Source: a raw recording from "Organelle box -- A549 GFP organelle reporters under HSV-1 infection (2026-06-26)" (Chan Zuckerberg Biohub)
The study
Live A549 human lung adenocarcinoma cells, each well carrying one GFP-tagged organelle marker, are left uninfected or infected with mCherry-tagged herpes simplex virus 1 at MOI 3 and imaged every 3 h on a spinning-disk confocal.

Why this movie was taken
It is one of 9 uninfected control fields for the H2BC21 (chromatin) marker, to be compared with 32 infected fields; nobody chose it for what it shows. Four panels of one field: top left, GFP-H2BC21 (maximum projection, which may not span the cells' whole depth); top right, label-free phase reconstructed from brightfield, one plane; bottom left, the virus's mCherry channel, one plane, same fixed contrast as in infected wells; bottom right, Hoechst (DNA), one plane. 0.352 µm per pixel. Seven frames at 0, 3, 6, 9, 12, 15 and 18 h after virus was added to the infected wells; no virus was added here. Fluorescence is shown with gamma 0.7 and the brightest parts can saturate. No correction for bleaching, drift or focus. Cells can move, divide or detach unseen between frames. Fields of one well may overlap and are not independent replicates.

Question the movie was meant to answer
Without virus, how do the cells, their nuclei and chromatin, and the signal in each channel look over 18 h, and what, if anything, changes?

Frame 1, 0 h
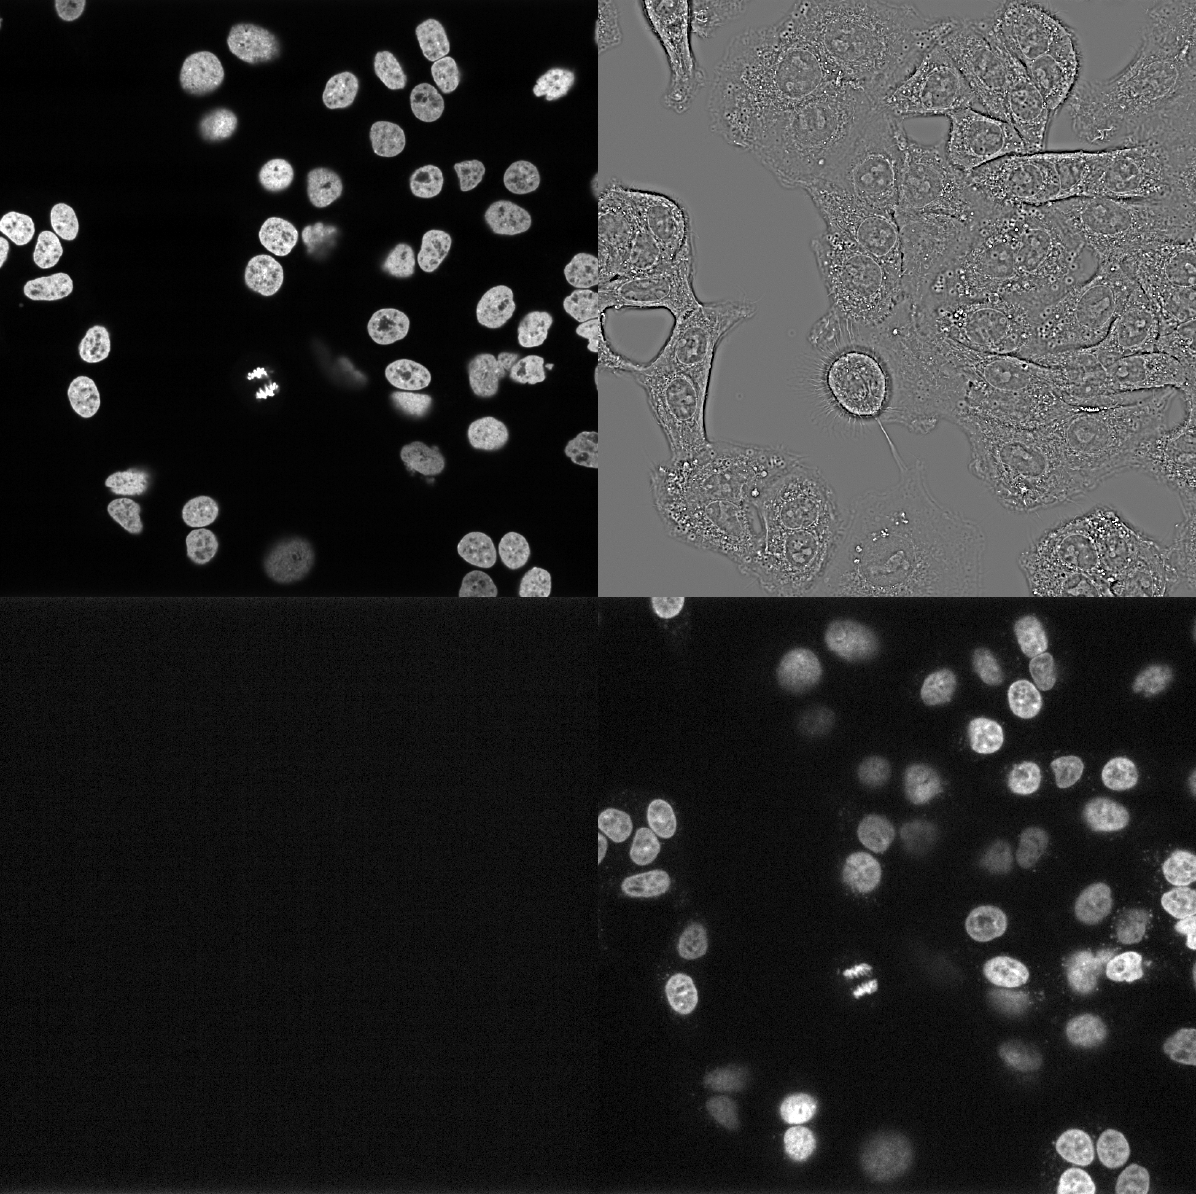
A549 cells, an epithelial lung cancer line, are growing here as a subconfluent sheet with open substrate at its edges, and cycling without virus. Their GFP-tagged H2B is a core histone that packages DNA into nucleosomes, so it reports where chromatin lies and how densely it is packed, while Hoechst reports the DNA itself. In other work, HSV-1 builds replication compartments inside the nucleus that push host chromatin toward the rim. This field shows what nuclei do without that pressure.

Most cells are in interphase: H2B fills oval nuclei with a fine mottle of denser and looser chromatin, broken by dark gaps that match nucleoli in phase, and Hoechst broadly agrees. One cell is in anaphase, its chromatids compacted into two bright, parallel, still closely spaced plates. It has rounded up in phase but stays tethered by radiating retraction fibres. Closely paired nuclei elsewhere may be recent sisters, though crowding would look similar.

Nuclei already vary without infection. A few on the right are lobed, with small chromatin bodies beside them, probably reflecting this line's unstable genome, and a spread cell at the bottom has a large, dim nucleus. Some Hoechst dimness is just nuclei outside its single plane. The mCherry channel shows no cell-shaped signal, as expected without virus.

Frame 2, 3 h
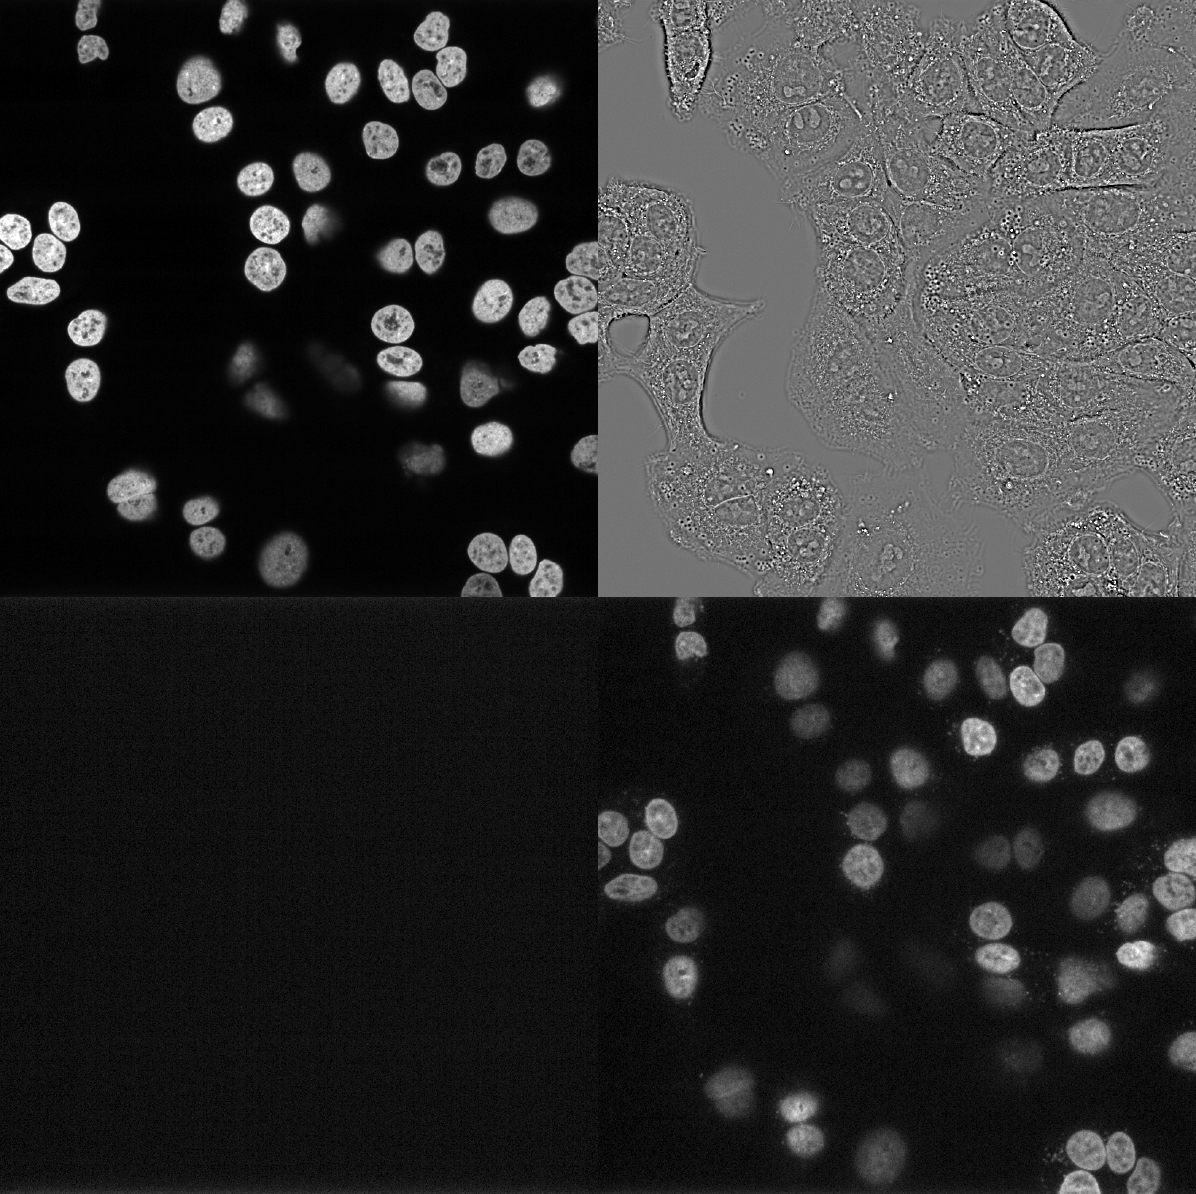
The cell caught in anaphase has finished dividing, and its daughters have returned to interphase. Where the two compact plates were, two separate nuclei now show diffuse H2B, so the chromatin has decondensed; phase shows the round body and its retraction fibres replaced by broad, thin cells. Mitotic exit normally dephosphorylates chromosomal and adhesion proteins, letting chromatin loosen and integrin contacts re-form. The daughters' dimness in H2B and Hoechst probably reflects chromatin spread through a larger volume, plus flat nuclei lying out of focus, rather than DNA loss.

Near the top, two smaller nuclei lie where one large one was, possibly an unseen division, although migration could also explain it. The cells at left have spread, shrinking the gap they enclose, and two nuclei below them now press together. Most other interphase nuclei keep their mottle and nucleolar gaps. Nearly all of them have dimmed in Hoechst, by about a third in a typical nucleus, while H2B holds steady. A loss this general, in nuclei that have not divided, points to dye bleaching or loss, with focus adding to it in some, rather than to a chromatin change. mCherry remains at background.

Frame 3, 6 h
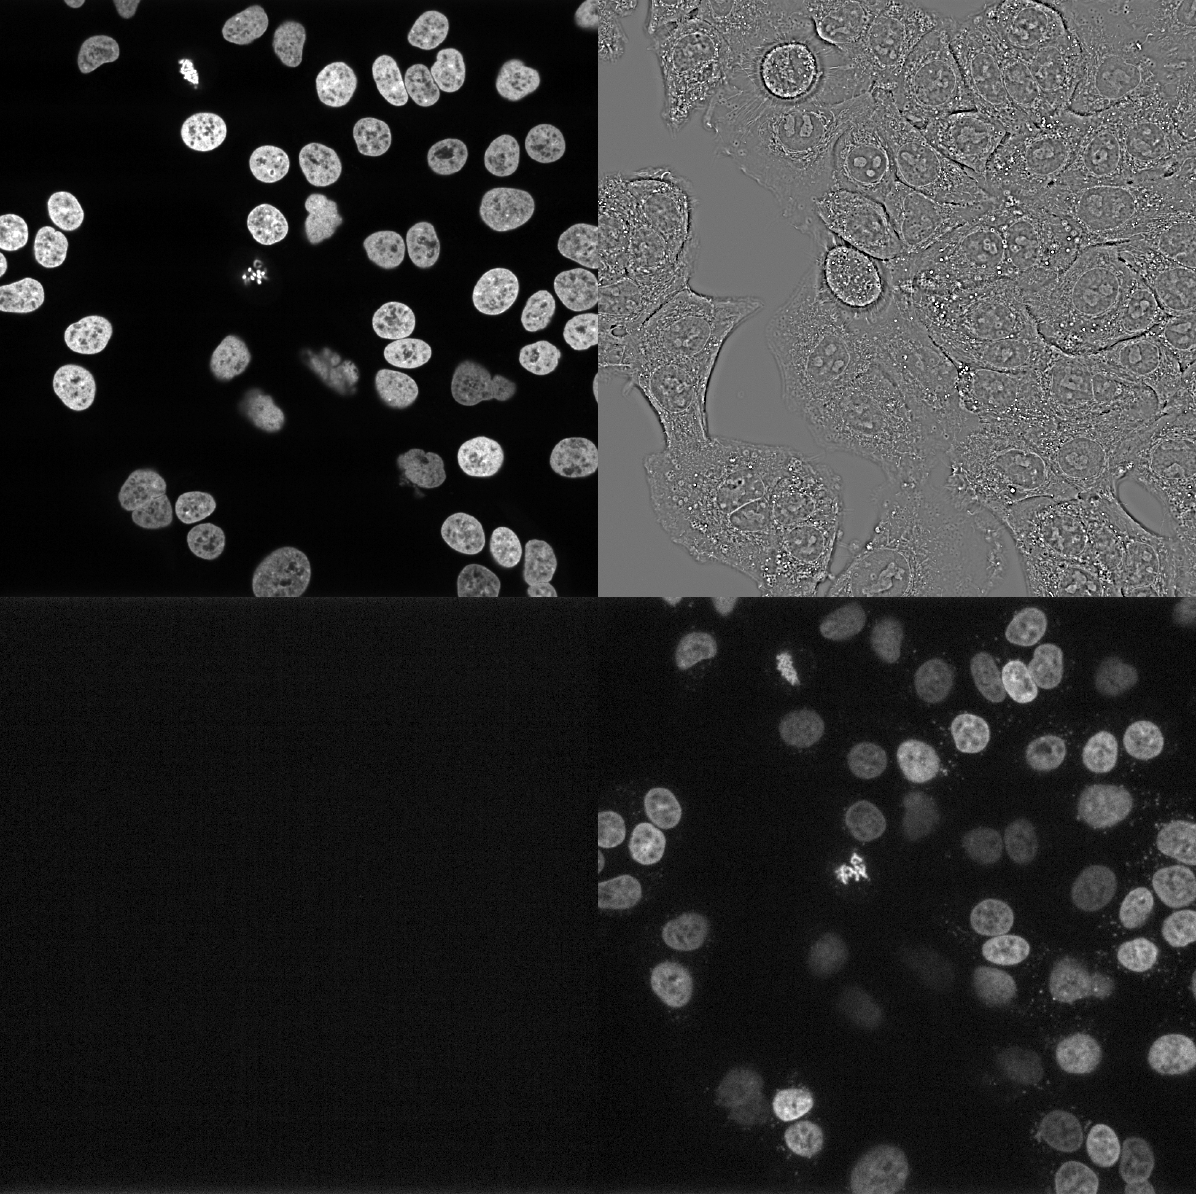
Two more cells have entered mitosis, so the uninfected sheet is still cycling. The large nucleus near the upper left and the lower nucleus of the pair at the inner sheet edge were both in interphase at 3 h. Each now lies in a rounded cell with a crisp phase rim and has condensed its chromatin intensely. The upper cell's chromatin forms a short, ragged bar, probably a plate near metaphase seen side-on. The lower cell's chromosomes form a branched cluster in Hoechst, consistent with prometaphase. H2B shows only scattered dots there, probably because its projection misses part of the tall cell. Apoptotic fragmentation could look similar, but neither cell blebs. CDK1 normally drives this condensation and rounding.

The dim central pair, probably the earlier daughters, is now sharper and brighter in H2B, which favours focus over dilution for their earlier dimness. Better focus also resolves lobes and side bodies on nearby nuclei, so these need not be new. Other nuclei remain mottled, and mCherry stays at background.

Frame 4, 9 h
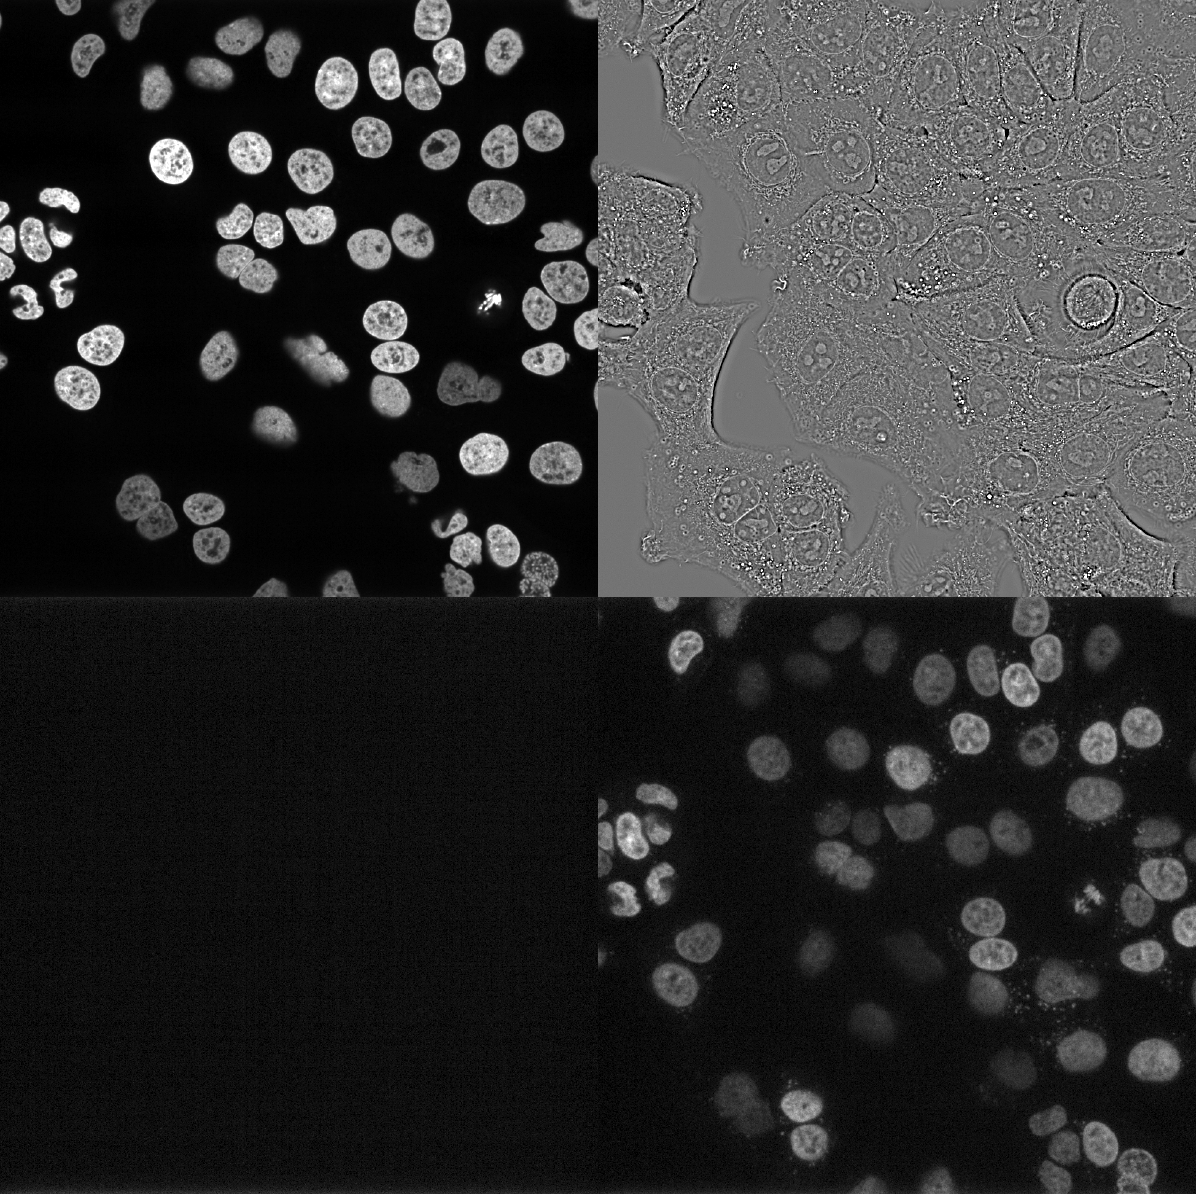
Division is continuing across this uninfected sheet, which has gained about ten nuclei since 6 h, and both mitoses from 6 h appear to have finished. Two uncondensed nuclei now lie near the upper cell's former plate and both rounded bodies have re-spread, which argues against apoptosis. Around the lower cell, two close pairs have replaced one condensed cluster and one interphase nucleus, so that neighbour probably also divided unseen; A549 mitosis usually fits within the 3 h gap.

The left island and lower right corner also hold more nuclei, several small, crescent-shaped and facing a partner. Nuclei can look like this while the envelope re-forms around decondensing chromatin, so recent divisions are likely, though crowding could also indent them. The spread cell at the bottom may have divided too, but its nuclei are cut by the field edge.

At right, a large interphase nucleus has condensed into a ragged cluster inside a rounded cell, probably prometaphase. At lower right, two touching nuclei have turned coarsely granular together in both H2B and Hoechst. They may be in prophase, perhaps in step because they share one cytoplasm, but the cell has not rounded and another cause of chromatin compaction is possible. mCherry remains at background, so these chromatin changes occur without virus.

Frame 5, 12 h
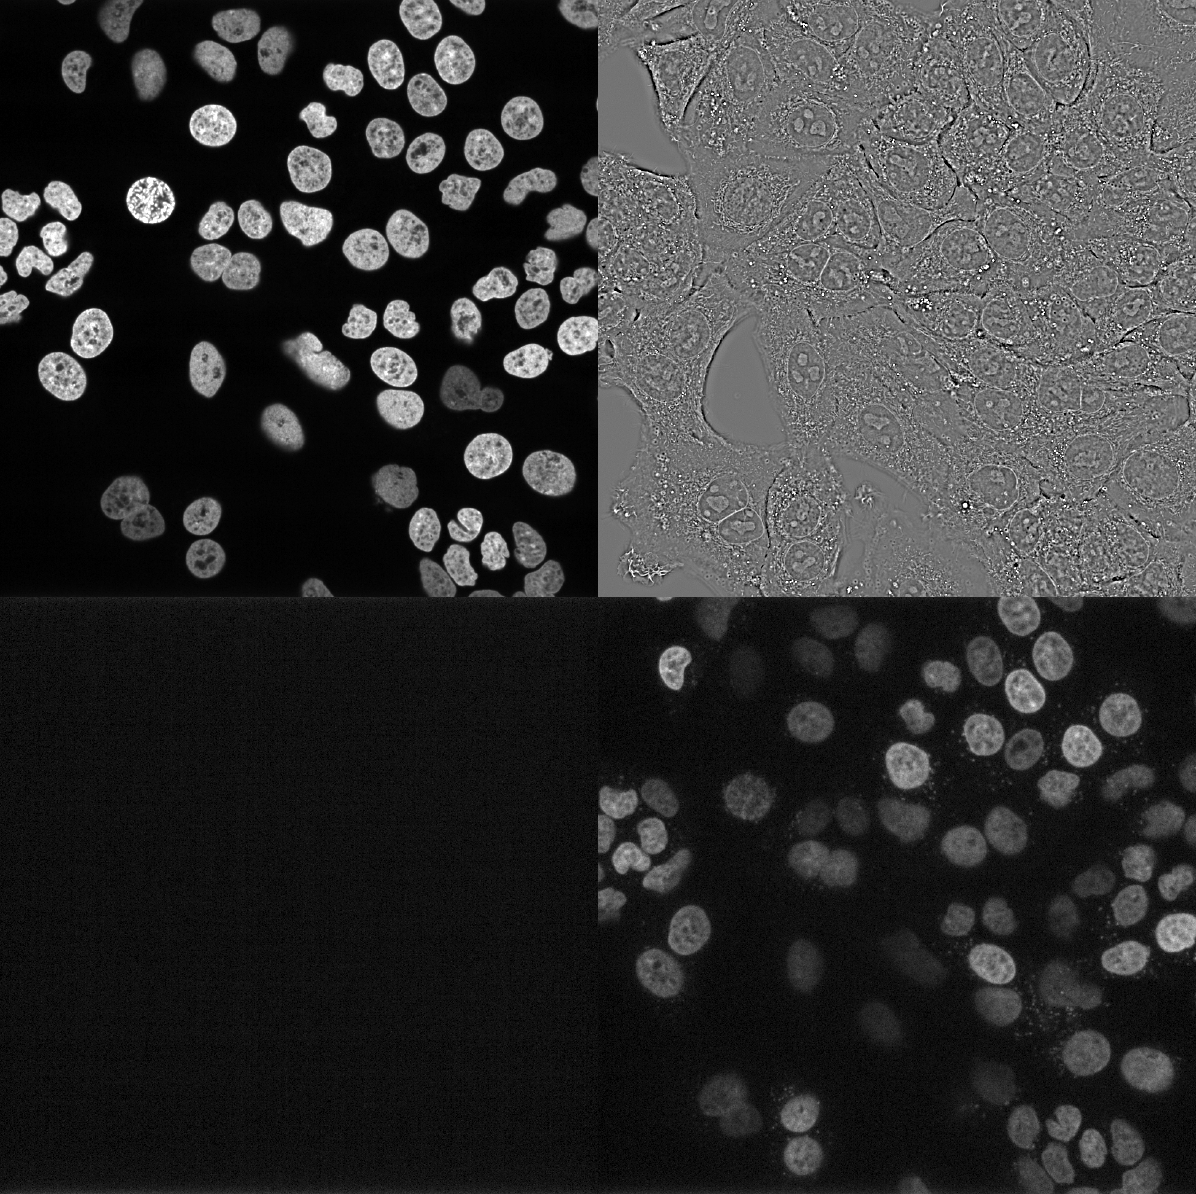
Division continues at a similar pace across this uninfected sheet. The 9 h prometaphase cell has lost its round body, and two uncondensed nuclei now lie beside its former position, probably its daughters. At least three large interphase nuclei, near the top, centre and right, have each been replaced by two smaller, lobed ones, probably divisions completed unseen. At lower right, the two granular nuclei have given way to smooth ones in the same place. Their chromatin has loosened again, but without clear small, lobed daughters and with the lower one cut by the field edge, the frame cannot say whether they divided or only compacted for a while.

Another cell is just entering mitosis: at upper left, H2B has resolved into bright, separate threads inside a still-round outline, and its nucleoli have faded in phase. This is late prophase, when condensin compacts chromosomes and ribosomal transcription shuts down. It is unlikely to be a 6 h daughter, since a full cycle takes about a day.

The left island's crescent nuclei have filled out, favouring post-mitotic re-expansion over crowding. Spreading cells have bridged the open substrate, splitting it into pockets. mCherry remains at background.

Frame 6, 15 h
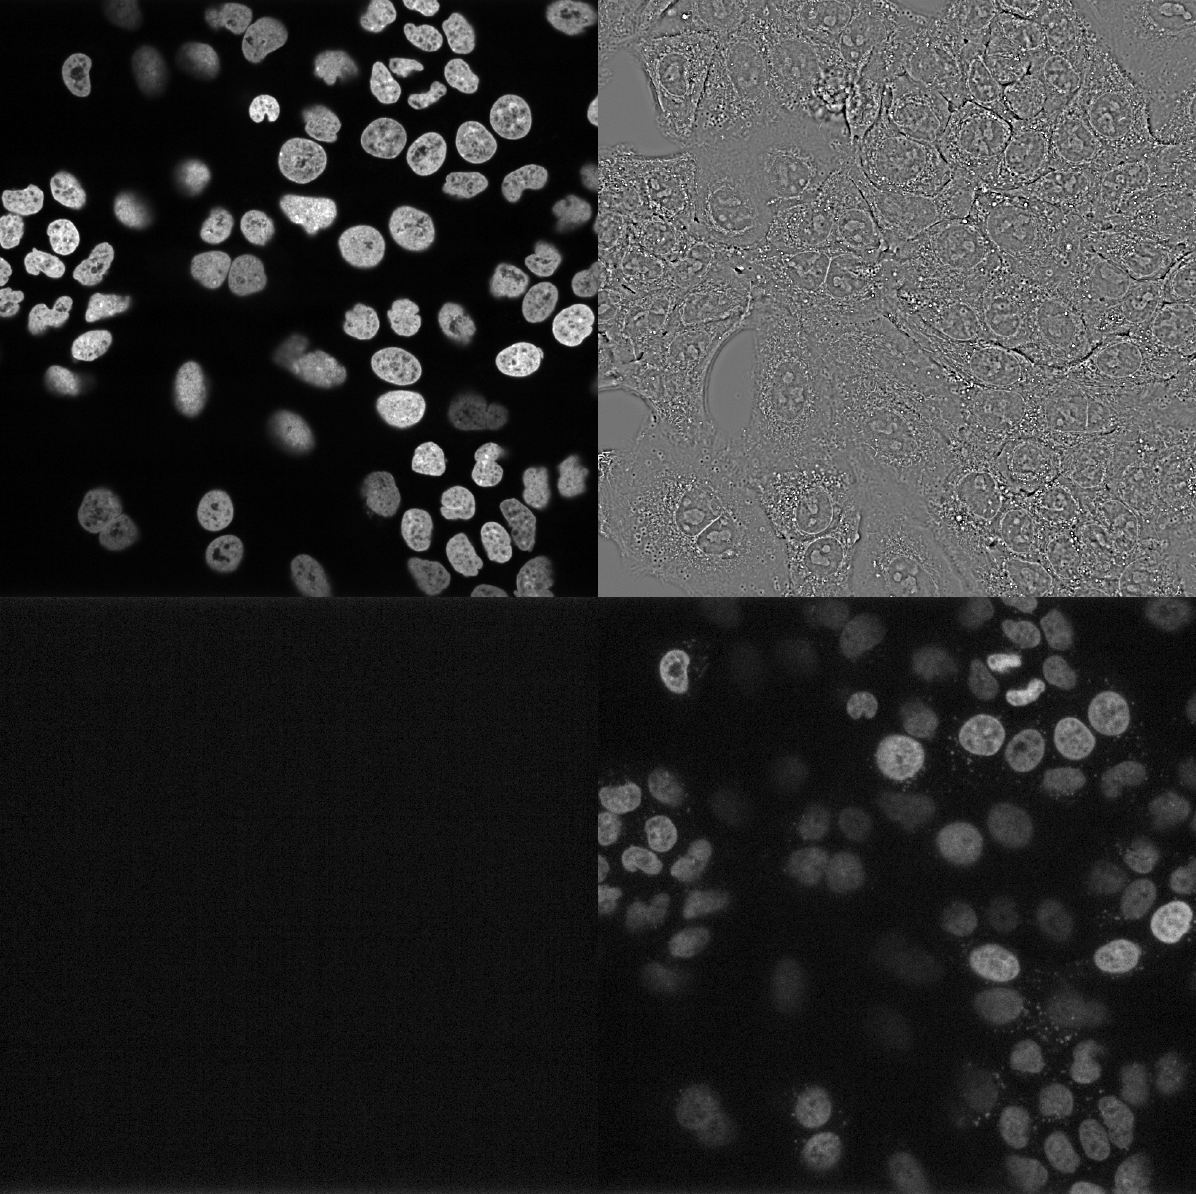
Division continues, so the uninfected sheet is gaining cells. The 12 h prophase nucleus is gone, and two uncondensed nuclei lie near its position with nucleoli visible in phase, probably its daughters, although one could be a nearby nucleus that moved in. Two large nuclei at left and two at lower right have each apparently been replaced by a smaller pair, divisions probably completed unseen. The upper cluster has also gained nuclei. Two there are narrow, compact and Hoechst-bright, probably sisters in telophase or early G1, before nuclear import re-expands them.

Left of them, a small, notched, H2B-dense nucleus lies beside a blebbed, granular body. The large, H2B-rich nucleus that lay close by at 12 h is gone, and the notched one has about half its area and half its H2B. That fits one daughter of a fresh division, with the other perhaps out of focus in the blebbing cell, since cells often bleb as they finish cytokinesis. A dying cell remains possible.

Some central nuclei have lost their H2B mottle while phase still shows nucleoli, so focus is likelier than reorganised chromatin. Thin, spreading cells keep shrinking the substrate gaps. mCherry stays at background.

